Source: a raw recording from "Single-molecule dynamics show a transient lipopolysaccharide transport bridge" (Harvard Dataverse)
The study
The authors label one subunit of the machine at a time (LptA, B, C, D or E) and film single molecules in bacteria, inferred to be live Escherichia coli. These proteins carry LPS from the inner to the outer membrane. Other recordings in the collection use induced LptC variants or LpxC inhibition.

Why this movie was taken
It is one of many untreated recordings, made fast enough for tracking. Yellow to white is LptD, the outer-membrane barrel (tag and dye unknown). TIRF lights only the cell side next to the coverslip. Blue is one inverted phase-contrast still taken about 48 s earlier and repeated in every frame; it cannot show change and may be slightly offset. There is no stimulus. These are the first 150 of 600 frames, 0.10 s apart (0 to 15.2 s), in a spot-rich 30.7 µm square at 0.080 µm per pixel. Smoothing, a static background subtraction and fixed contrast were applied; the brightest spots saturate. There is no bleach or drift correction. Spots can vanish by bleaching, blinking or leaving the lit zone, and some may be dye on the glass. Brightness and spot counts cannot be compared between movies.

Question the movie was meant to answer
How do single labelled LptD molecules behave over time in untreated cells?

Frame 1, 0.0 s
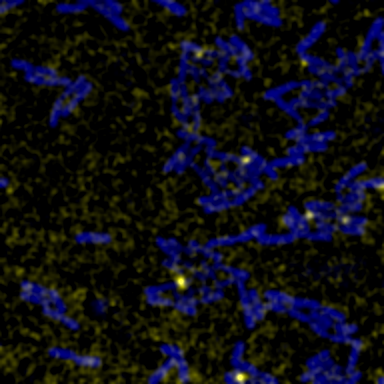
These are *E. coli* cells, whose outer membrane keeps out many toxic compounds because LPS fills its outer leaflet. LPS is made at the inner membrane, and other work shows that LptB2FG uses ATP to extract it and pass it through LptC and a periplasmic bridge of LptA to LptD. LptD is a β-barrel plugged by the lipoprotein LptE; its periplasmic domain docks the bridge, and its barrel opens sideways to release LPS into the outer leaflet. Following single LptD molecules asks how freely this exit gate moves and, indirectly, whether bridging to the inner membrane might restrain it. Outer-membrane barrels generally diffuse slowly and within small areas, so little travel would not by itself prove a bridge.

At this moment only a few LptD molecules are detectable: roughly half a dozen compact spots lie on or beside cells in the clustered groups, while most cells, including the isolated rod in the close-up, show none above the grainy background. Cells normally carry many LptD copies, so labelling is probably sparse or most dyes are already dark. The tight spots suit molecules that moved little during the exposure, but one frame cannot establish mobility, and the brightest could be several molecules or dye on the glass.

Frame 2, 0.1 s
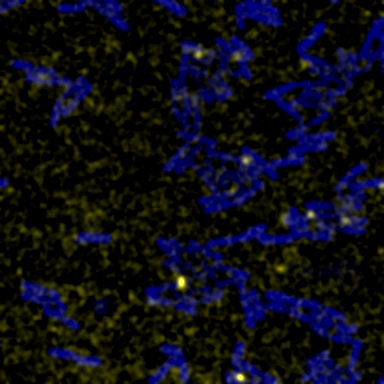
The detectable LptD molecules stay essentially where they were over this tenth of a second, as expected for a barrel embedded in a crowded outer membrane. The brightest spots in the clustered cells reappear within about a pixel or two, close to what noise alone could produce. A small soluble protein in the cytoplasm would typically travel a micrometre or more in this time and blur out, so these spots do not behave like freely diffusing protein. An ordinary outer-membrane barrel, however, would probably move less than 0.1 µm per frame. This single step therefore cannot separate LptD held by an LptA bridge from unbridged LptD, or from dye stuck to the glass.

A few faint spots strengthen, one in an upper-cluster cell and another on bare glass between groups. With one frame each, and one outside any cell, they may be blinking or noise rather than LptD arriving. The sparse cells in the close-up show only changing background grain.

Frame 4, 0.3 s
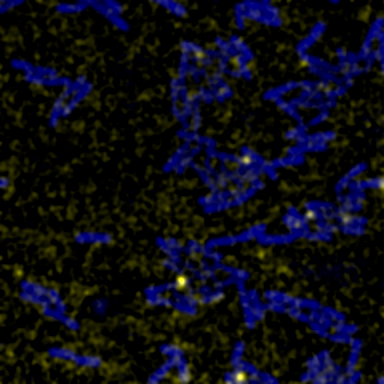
The brightest LptD signals still hold their places, so any sideways movement of these barrels remains below about 0.1 µm over 0.2 s. The persistent spots in the middle, right and lower cell clusters each reappear within about a pixel. Even an unbridged outer-membrane barrel diffusing at about 0.01 µm²/s, a plausible value from other work, would typically move only about 0.09 µm in this time, so attachment to LptA is still untested. The brightest spot sits at the edge of a gap between cells, so dye on the glass also remains possible there.

Signal strength varies more than position. That same spot dims at 0.2 s and recovers without moving, which is more likely dye or detection fluctuation than LptD leaving and returning. Weaker signals in the upper cluster and one left-hand cell fade, probably by blinking, bleaching or sinking into noise. The bare-glass signal weakens by about a third but stays well above background at its site, so a stuck dye explains it better than noise.

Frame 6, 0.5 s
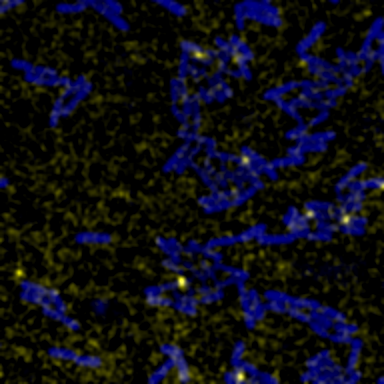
The detectable LptD molecules still show no clear travel, which fits slow or confined barrels in the outer membrane but does not identify what restrains them. The brightest spots in the middle, lower and right-hand clusters remain within about 0.1 µm of their positions at 0.3 s. Over the full half-second, an unbridged barrel diffusing at the 0.01 µm²/s considered earlier would typically move only about 0.14 µm, so bridged and unbridged LptD remain hard to tell apart.

The signal in the far-right cluster strengthens in place over two frames, as does one in the upper cluster. Both were already faintly present at 0.3 s, so this is probably dye or detection fluctuation rather than newly inserted LptD. A spot nearly a micrometre outside the left-hand cell pair weakens and then returns brighter at the same place. Dye on the glass is the likeliest source, showing that a stationary, flickering spot need not be LptD in a membrane.

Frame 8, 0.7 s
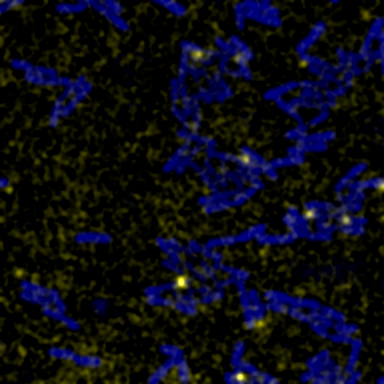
The brightest LptD signals remain confined on this timescale. Those in the middle, lower and right-hand clusters shift by less than about 0.1 µm over these 0.2 s. The barrel diffusing at 0.01 µm²/s considered earlier would typically cover about 0.17 µm in the full 0.7 s, so the continued lack of obvious travel begins to favour slower or confined motion. Crowding among outer-membrane proteins and LPS could cause that without an LptA bridge, and dye on the glass would also stay put.

Signal still changes more than position: one far-right-cluster spot dims in place, while the flickering spot outside the left-hand cell pair weakens again, consistent with dye or detection fluctuation. The upper-cluster signal persists and changes shape slightly, but it is too weak to establish movement. A signal beside the end of a lower-cluster cell becomes distinct only at 0.7 s. It could be LptD, a dye recovering from a dark state, or noise; one clear frame cannot show newly inserted LptD.

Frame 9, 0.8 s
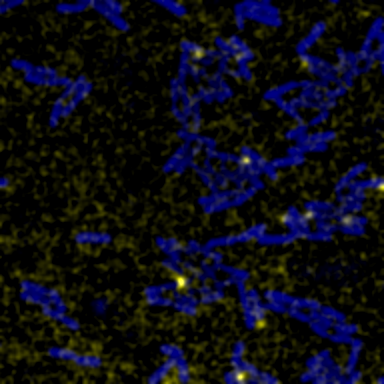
The detectable LptD molecules still show no clear travel: the brightest spots in the middle, lower and right-hand clusters stay within about 0.1 µm over this step, so slow or confined barrels remain the simplest reading. The dimmer far-right-cluster signal looks broader, but it is too weak to show movement.

The signal beside the end of the lower-cluster cell persists in a second frame at nearly the same place, making pure noise less likely, though its position at the cell's edge leaves LptD and dye on the glass both possible. Another signal brightens beside the right-hand cluster, about 2 µm from a bright spot that remains, so it is not that molecule relocating. The same site was faintly lit at 0.0 to 0.1 s and then dark, which suits one held emitter blinking. Other work shows LptD maturing over many minutes, as its disulfides rearrange with LptE's help, so fresh assembly is an unlikely source.

The flickering spot outside the left-hand pair falls to about half its recent strength but stays above background, so its dye is dimmer rather than gone.

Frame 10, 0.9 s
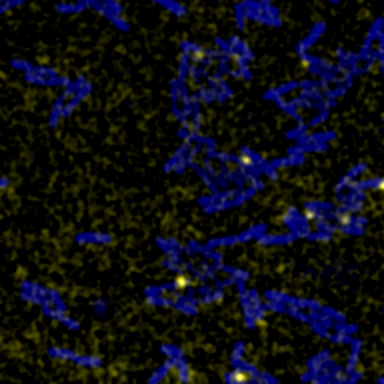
The brightest LptD molecules remain held in place, while the weaker signals mostly change in strength. Spots in the middle, lower and right-hand clusters return within about 0.1 µm, so nothing here shows a barrel starting to roam or tells bridged from unbridged LptD.

The dimmer far-right-cluster signal brightens, and its centre shifts by about 0.2 µm. Taken as free diffusion, that single step would imply roughly 0.1 µm²/s, about ten times the barrel value used earlier. Noise on a weak, broad spot, or two nearby dyes changing in relative brightness, is more likely than LptD breaking free, though a real hop cannot be excluded.

The signal beside the lower-cluster cell end weakens only slightly and is clear for a third frame at the same place, so it is a real emitter rather than noise. The signal beside the right-hand cluster loses about a third of its strength. Neither change shows LptD entering or leaving the outer membrane.

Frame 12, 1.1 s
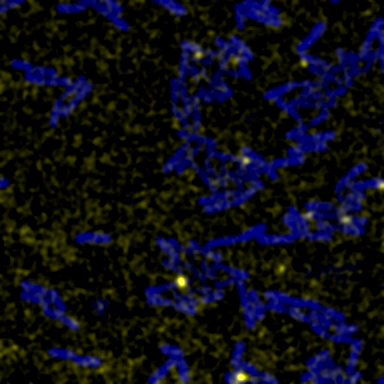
The LptD molecules still hold their places, and the possible hop in the far-right cluster was not the start of free movement. That weaker signal stays within about 0.1 µm of its 0.9 s position through 1.1 s, which favours localisation noise or a small confined displacement over a barrel breaking free. The right-hand-cluster spot loses about a third of its light in place at 1.1 s and the middle one dims slightly, most likely from dye or detection fluctuation. A second upper-cluster signal brightens at 1.0 s and then weakens.

The signal beside the lower-cluster cell end is gone by 1.0 s after about three clear frames, as expected for a dye that blinks off or bleaches. A small spot about 2 µm from the nearest cell sharpens at 1.1 s at the same place as the bare-glass signal of 0.1 s. A dye stuck to the glass is its likeliest source, and it holds its place much as the LptD signals do. Bridged and unbridged LptD therefore remain unresolved.

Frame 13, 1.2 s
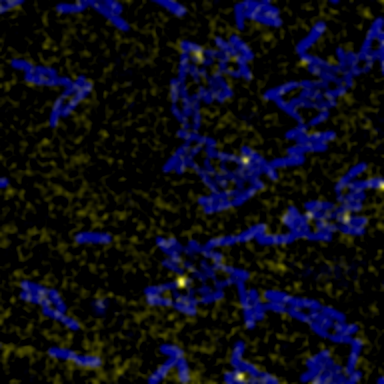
The LptD molecules still hold their places, with the signals in the middle and lower clusters shifting by less than about 0.1 µm. The weaker far-right-cluster signal narrows and shifts by up to 0.2 µm, but it has changed shape before without going on to travel, so noise or small confined motion remains likelier than release. The upper-cluster signal stretches slightly, too faintly to count as movement.

The bright signal at the bottom edge dims in place, as does the one beside the upper-right cluster, most simply through dye or detection fluctuation. The bare-glass spot weakens and broadens but stays above background at its site, as a flickering stuck dye would.

Staying put need not mean inactivity. From other work, a growing cell exports roughly a thousand LPS per second, so if a few hundred machines share that load, a working LptD could pass several LPS within this 1.2 s. The movie cannot show that transport.

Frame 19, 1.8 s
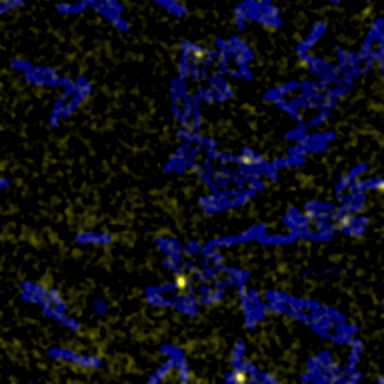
The brightest LptD molecules remain held in place. From 1.2 to 1.8 s, the signals in the lower cluster, at the bottom edge and beside the far-right cluster shift by clearly less than 0.1 µm, while a barrel diffusing freely at 0.01 µm²/s would typically cover about 0.15 µm. Several spots falling short together leans toward slower or confined motion, but an LptA bridge, membrane crowding and dye on the glass all remain possible.

The right-hand-cluster signal keeps fading in place, to a little over a third of its 1.0 s strength by 1.5 s, and has begun to recover by 1.8 s. The weaker far-right-cluster signal brightens sharply at 1.5 s without travelling, then dims again. Opposite changes at two fixed sites nearly 3 µm apart point to independent dye fluctuation, not to LptD passing between them or an illumination change. The far-right centre wanders by 0.2 to 0.3 µm but was near its 1.2 s position when brightest, which weakens the case for release.

In the upper cluster, a second signal about 3 µm from the first stands out at 1.3 to 1.4 s and then fades. Both are visible at once, so this is blinking or bleaching rather than one molecule jumping.

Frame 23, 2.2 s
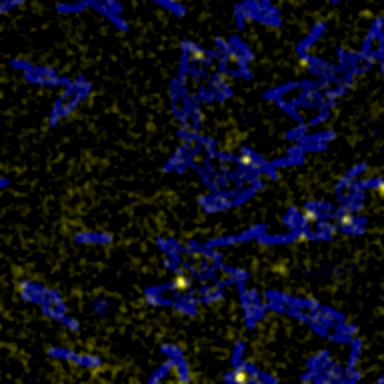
The brightest LptD signals remain held in place, while several weaker ones flicker at fixed sites. The middle, lower and bottom-edge spots shift by less than about 0.1 µm, against roughly 0.13 µm expected over 0.4 s at 0.01 µm²/s, so this interval alone adds little evidence for confinement.

The far-right-cluster signal stays about a quarter below its 1.8 s strength at 1.9 to 2.0 s, then returns bright within about 0.2 µm. The signal beside the upper-right cluster fades and recovers at the same site. Such returns favour signal fluctuation over LptD leaving and another arriving. The second upper-cluster signal also reappears weakly at about its earlier distance from the first, making permanent bleaching at 1.4 s less likely.

A signal at the right-hand cluster's lower edge, weak and intermittent at 1.9 to 2.1 s, stands out at 2.2 s, and one at a left-hand cell end shows only then, too briefly to identify. Any bridge would join LptD to a complex that can itself move in the inner membrane, so bridging would probably slow LptD without necessarily fixing it in place.

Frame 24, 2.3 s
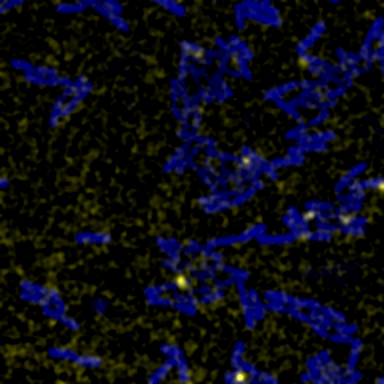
The LptD molecules stay in place over this tenth of a second, and only their signal strength changes clearly. The lower-cluster, bottom-edge and right-hand-cluster spots return within about 0.1 µm, no more than a barrel at 0.01 µm²/s would typically cover in one frame, so this step adds nothing for or against a bridge.

The middle-cluster spot dims sharply without moving, while the far-right and upper-cluster signals dim and spread. The lower-cluster and bottom-edge spots remain bright, although saturation could mask a modest loss, so independent dye fluctuation is likelier than a field-wide drop in illumination or focus. A labelled barrel diffusing out of the lit zone would probably need longer and should shift sideways first.

The signal at the left-hand cell end is gone after one clear frame, so noise or a brief blink explains it as well as LptD. The one at the right-hand cluster's lower edge persists only as a weak, broad patch, still too faint to identify.

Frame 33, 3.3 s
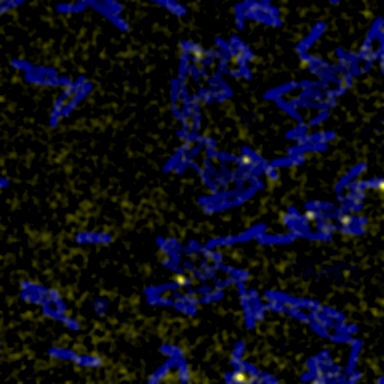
The LptD molecules stay confined for another full second, and the case against free diffusion at 0.01 µm²/s strengthens. The signals in the middle and right-hand clusters, at the bottom edge, and the weaker one in the far-right cluster all end within about 0.1 µm of where they began. Free movement at that rate would typically cover 0.2 µm, and each spot would have only about a one-in-five chance of staying so close. Slower diffusion, crowding, an LptA bridge or dye on the glass remain possible, and we follow spots that stay put most easily.

The lower-cluster spot separates into two sources. Until 3.0 s it is bright and elongated; by 3.2 to 3.3 s it has become dimmer and compact, and its centre has shifted about 0.1 µm. The lost light was centred roughly 0.4 µm from what remains. One of two neighbouring dyes going dark explains this better than one LptD moving, though the pair could sit in a membrane or on the glass.

The middle-cluster signal recovers at its site by 2.4 s. The blinking site beside the right-hand cluster lights again from 2.9 s, while the patch at that cluster's lower edge fades.

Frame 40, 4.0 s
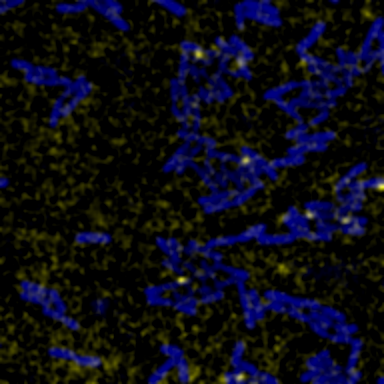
The well-resolved LptD molecules remain in slow or confined states, but a faint one may be moving. If bridges to the inner membrane form and break over seconds, release could appear as a held molecule beginning to wander. Signals in the middle, right-hand and far-right clusters and at the bottom edge instead end within about 0.1 µm of their 3.3 s positions, against roughly 0.17 µm expected at 0.01 µm²/s. In the upper cluster, however, the second signal brightens as its centre shifts progressively by about 0.4 µm between 3.7 and 4.0 s, staying a single spot. A mobile LptD fits this, but so could one faint emitter fading as a neighbour lights.

The lower-cluster spot stays dim and compact at its shifted position, so the second source there remains dark. The bottom-edge signal loses roughly 40% of its light at 3.4 to 3.5 s without moving and does not recover fully by 4.0 s. One of several dyes going dark is the simplest cause. The far-right signal falls to about half by 3.4 s and returns at the same site by 3.9 s. The site beside the right-hand cluster relights from 3.7 s, and the bare-glass dye persists in place.

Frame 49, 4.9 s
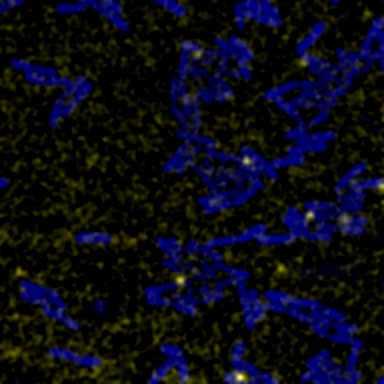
The persistent LptD molecules stay restrained through this 0.9 s. The middle, right-hand, lower and bottom-edge signals finish within about 0.1 µm of their 4.0 s sites, against roughly 0.19 µm expected at 0.01 µm²/s. In other work, Mg²⁺ bridging between neighbouring LPS confines them strongly (PMC13043748), and outer-membrane proteins pack into islands, so LptD's surroundings could hold it even without an LptA bridge. Comparing its motion with that of LptC in the inner membrane would test the bridge better.

The second upper-cluster signal is the exception. It reaches its brightest at 4.1 s, about 0.5 µm from where it lay at 3.7 s, holds there to 4.2 s and fades by 4.3 s; light then reappears at 4.4 s about 0.5 µm back. One LptD moving out and returning is possible, but two blinking emitters in adjoining cells would look much the same.

The middle signal dims at 4.5 s and recovers in place, and the bottom-edge signal regains part of its lost light, again like dye changes. The site beside the right-hand cluster stays lit until 4.7 s, a full second at one place. The bare-glass signal keeps its site too, so stuck dye can mimic confined LptD.

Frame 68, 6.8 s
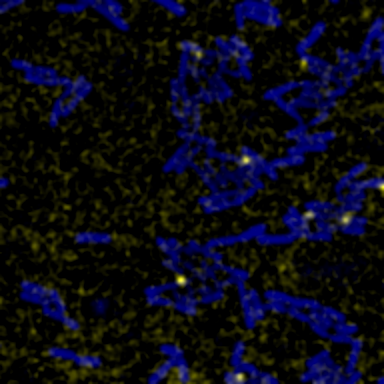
The LptD molecules remain held over 1.9 s, the longest interval so far. The middle, lower and bottom-edge signals end within about 0.1 µm of their sites, whereas free diffusion at 0.01 µm²/s would typically carry each about 0.28 µm and leave only about one in eight so close. The right-hand-cluster signal also stays within about 0.1 µm. Confinement gains support for those spots that really are LptD. One further possible restraint is the cell wall: an LptA bridge must thread the peptidoglycan mesh, which could probably cage a bridged LptD.

The upper-cluster signal gains a second lobe about 0.7 µm away at 6.1 to 6.3 s, then the original spot flares at its usual site at 6.5 s and has dimmed by 6.8 s. A neighbouring dye briefly lighting up, then strong fluctuation, explains this better than LptD assembling or clustering that fast.

The flickering source outside the left-hand cell pair flashes at 5.0 s, drops to background by 5.1 s and does not clearly return. Such a one-frame loss suggests bleaching or a long dark state of a single dye on the glass, whereas the LptD signals in the clusters remain lit.

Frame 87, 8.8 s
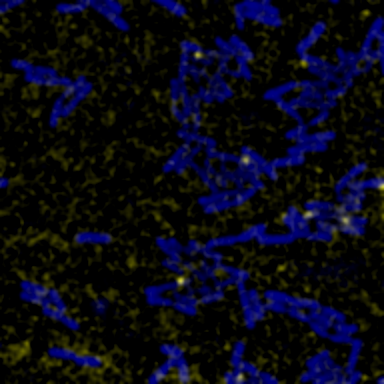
The detectable LptD molecules stay confined through another 2 s. The middle, lower, right-hand-cluster and bottom-edge signals all finish within about 0.1 µm of their 6.8 s sites, against roughly 0.28 µm expected for free diffusion at 0.01 µm²/s. In other work, cell growth pushes older outer-membrane proteins toward the poles as new ones insert, but at roughly a nanometre per second, far too slowly to show here.

The second source in the lower-cluster spot comes back. From about 7.3 to 8.6 s the spot brightens and its centre shifts by about 0.1 µm, then both changes reverse by 8.8 s. The added light sits about 0.35 µm from the steady source, at the same place as the light lost near 3.3 s. One fixed emitter that went dark for about 4 s and relit explains this; an LptD leaving and another landing on the same spot is less likely. At the edge of the gap between cells, stuck dye remains possible.

The site beside the right-hand cluster relights at 7.4 s and again from 8.5 s, still present more weakly at 8.8 s, about 2 µm from a spot that persists. Repeated light from one place suits a held, blinking emitter better than noise or newly assembled LptD.

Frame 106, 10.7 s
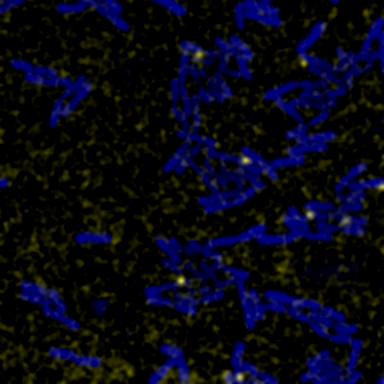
The LptD molecules stay restrained for another 1.9 s, while their dyes fluctuate independently. The middle, lower and bottom-edge signals end within about 0.1 µm of their 8.8 s sites, against roughly 0.28 µm for free diffusion at 0.01 µm²/s. The right-hand-cluster signal shifts slightly more, about 0.15 µm, but its trace was stretched at 8.8 s, so this is not convincing release. Another possible restraint is Lpp, the abundant lipoprotein that ties the outer membrane to the cell wall and might fence the space around LptD's periplasmic domain.

The far-right signal flares at 10.1 s as the right-hand-cluster signal dims, but both then return toward their usual strengths at their own sites, nearly 3 µm apart, so no molecule has moved between them. The upper-cluster signal nearly vanishes at 10.1 s and recovers in place, again favouring blinking over LptD exchange. A second signal about 1 µm from the bottom-edge spot is clear only at 10.7 s, too briefly to identify.

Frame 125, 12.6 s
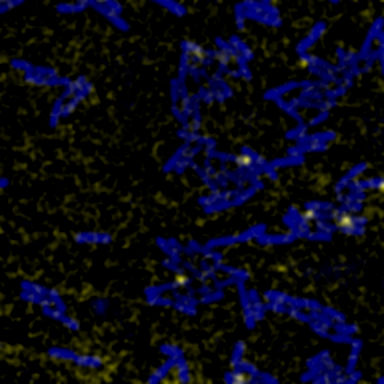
The persistent LptD signals stay held for a fourth consecutive two-second stretch, making free diffusion at 0.01 µm²/s hard to sustain for them. The middle and lower-cluster spots again end within about 0.1 µm of their sites. At that rate each would manage this about one time in eight per stretch, so four in a row would be well under one in a thousand. Slower drift is now constrained as well. A barrel diffusing ten times slower would typically have moved about 0.2 µm since the start, yet the middle, right-hand, far-right, first upper-cluster and bottom-edge signals all lie within about 0.07 µm of their first positions. In other work the monomeric barrel CirA wandered within areas about half a micrometre across (PMC13043748), so these signals look held more tightly than that. A bridge, packed neighbours or stuck dye could each do the holding.

The far-right signal dims by 11.6 s and is bright again at its site by 12.6 s, as expected for fluctuating dye. In the upper cluster, the second signal about 3 µm from the first returns at 12.2 to 12.5 s while the first persists, then fades, so it is not that LptD relocating. The second bottom-edge signal was gone by 11.0 s, favouring a blink or noise.

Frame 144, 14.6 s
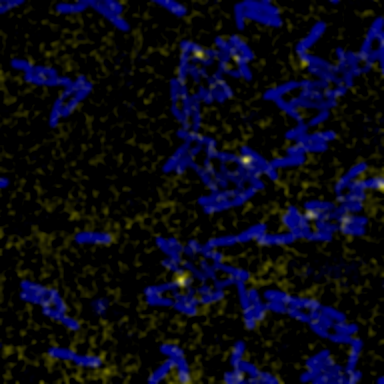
The persistent LptD signals remain restrained through another 2 s, while their dyes fluctuate. The middle and lower-cluster signals stay within about 0.1 µm of their sites. The right-hand-cluster signal shifts by roughly 0.1 µm, still under the 0.28 µm typical of diffusion at 0.01 µm²/s and too little to count as release. If a bridge did the holding, a long-lived one could keep LPS's greasy lipid A shielded across the watery periplasm and spare the cell from refilling a new bridge, but this movie cannot show that.

The far-right signal fades by 13.7 s and only partly recovers, and the bottom-edge signal is weaker at 14.6 s; blinking, bleaching or sinking below the lit zone could explain both. The lower-cluster signal dips at 13.3 s and recovers in place. In the upper cluster, the second signal reappears about 3 µm from the first while the first persists, so they are separate emitters, not one LptD travelling. The site beside the right-hand cluster is also lit for much of 13.5 to 14.6 s, at the place where it blinked before, as a held emitter would be.

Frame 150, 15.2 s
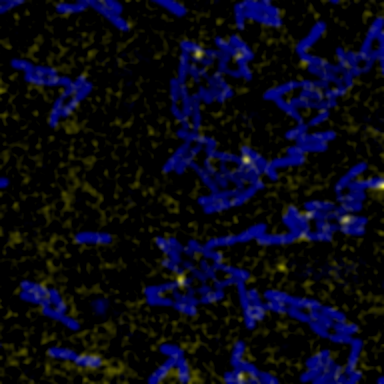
The persistent LptD molecules end this 15 s record still restrained. Over the last 0.6 s the middle, lower and first upper-cluster signals stay within about 0.1 µm, against roughly 0.15 µm expected at 0.01 µm²/s, so this interval alone adds little. Over the whole record, a free barrel at that rate would typically cover nearly 0.8 µm, and one ten times slower about 0.25 µm. Apart from the two-source lower spot, the main signals instead finish within about 0.1 µm of where they began, and their spread does not grow with time, so caging or still slower motion is favoured for them.

The far-right signal brightens sharply in place at 15.1 s, and the bottom-edge signal partly recovers, though it remains at less than half its opening strength, as expected if some of its dyes have bleached or gone dark. The right-hand signal dims by 15.2 s as another brightens about 1.9 µm away at that cluster's lower edge, where light has come and gone before; with the first still visible, blinking is likelier than a jump. The bare-glass spot still shines at the site it has held since the start, so stuck dye still competes with LptD held by a bridge or by membrane crowding.

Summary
*E. coli* builds LPS at its inner membrane; other work shows LptB2FG using ATP to extract it and pass it through LptC and an LptA bridge to LptD. The LptD–LptE barrel opens sideways to release LPS into the outer leaflet. From 0.0 to 15.2 s, only a handful of LptD signals persist, and none roams along a cell. The middle, right-hand, far-right, first upper-cluster, upper-right and bottom-edge signals all finish within about 0.1 µm of their starting sites. The lower-cluster signal shifts by about 0.12 µm only because one of its two sources goes dark near 3.3 s, relights from about 7.3 to 8.6 s and goes dark again.

Brightness changes far more than position. The right-hand signal falls to about a third at 1.5 s and recovers, the far-right one repeatedly halves and returns, and the bottom-edge one ends at less than half its opening strength. Dye blinking and bleaching explain this better than LptD leaving and being replaced. The movie shows restraint, possibly imposed by an LptA bridge, membrane crowding or both; LPS transport itself is not visible.

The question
The movie answers this partly. Detectable LptD signals in untreated cells mostly stay put for 15 s while flickering, as frames 0.0, 2.2, 6.8 and 15.2 s show. Their mean-squared displacement does not grow measurably between 0.1 and 10 s, which rules out free diffusion at 0.01 µm²/s and makes even 0.001 µm²/s very unlikely. Two other LptD recordings are similarly still. In two LptC recordings the same tracking finds inner-membrane signals spreading by roughly 0.3 µm in half a second, so real movement would have been detected. In other work the barrel CirA wandered within areas about 0.54 µm across (PMC13043748), and LptD here looks held more tightly.

The cause remains open. Bulk measurements found outer-membrane proteins and LPS immobile, with LptD in islands (PMC11912417), so crowding could suffice without a bridge. A spot nearly 2 µm from any cell stays lit and fixed throughout, so stuck dye can pass for held LptD. Long-lasting stationary spots are also easiest to follow, so faster LptD could be missed.

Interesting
1. Two weak sites, beside and at the lower edge of the right-hand cluster, light up again and again within about 0.2 µm of the same place. Each is probably one held emitter with a blinking dye, though different molecules could visit one docking site. Confidence is moderate for one emitter. Longer movies and dye-blinking measurements on fixed cells would help.

2. The second upper-cluster signal shifts progressively by about 0.5 µm between 3.7 and 4.1 s, and light is back near its usual site at 4.4 s. It could be a mobile, perhaps unbridged LptD, or two blinking emitters in adjoining cells. Confidence is low because it is faint and happens once. Full tracks, compared with LptA or LptC depletion, would test whether bridge loss produces such movers.

3. The lower-cluster spot holds two sources about 0.35 µm apart, one of which goes dark for about 4 s and relights in the same place. Two LptD molecules might share an outer-membrane protein island, or both dyes could be on the glass at the cell's edge. Confidence is high for two emitters, low for an island. Two-colour imaging with BamA or porins, plus unlabelled-strain controls, would help.

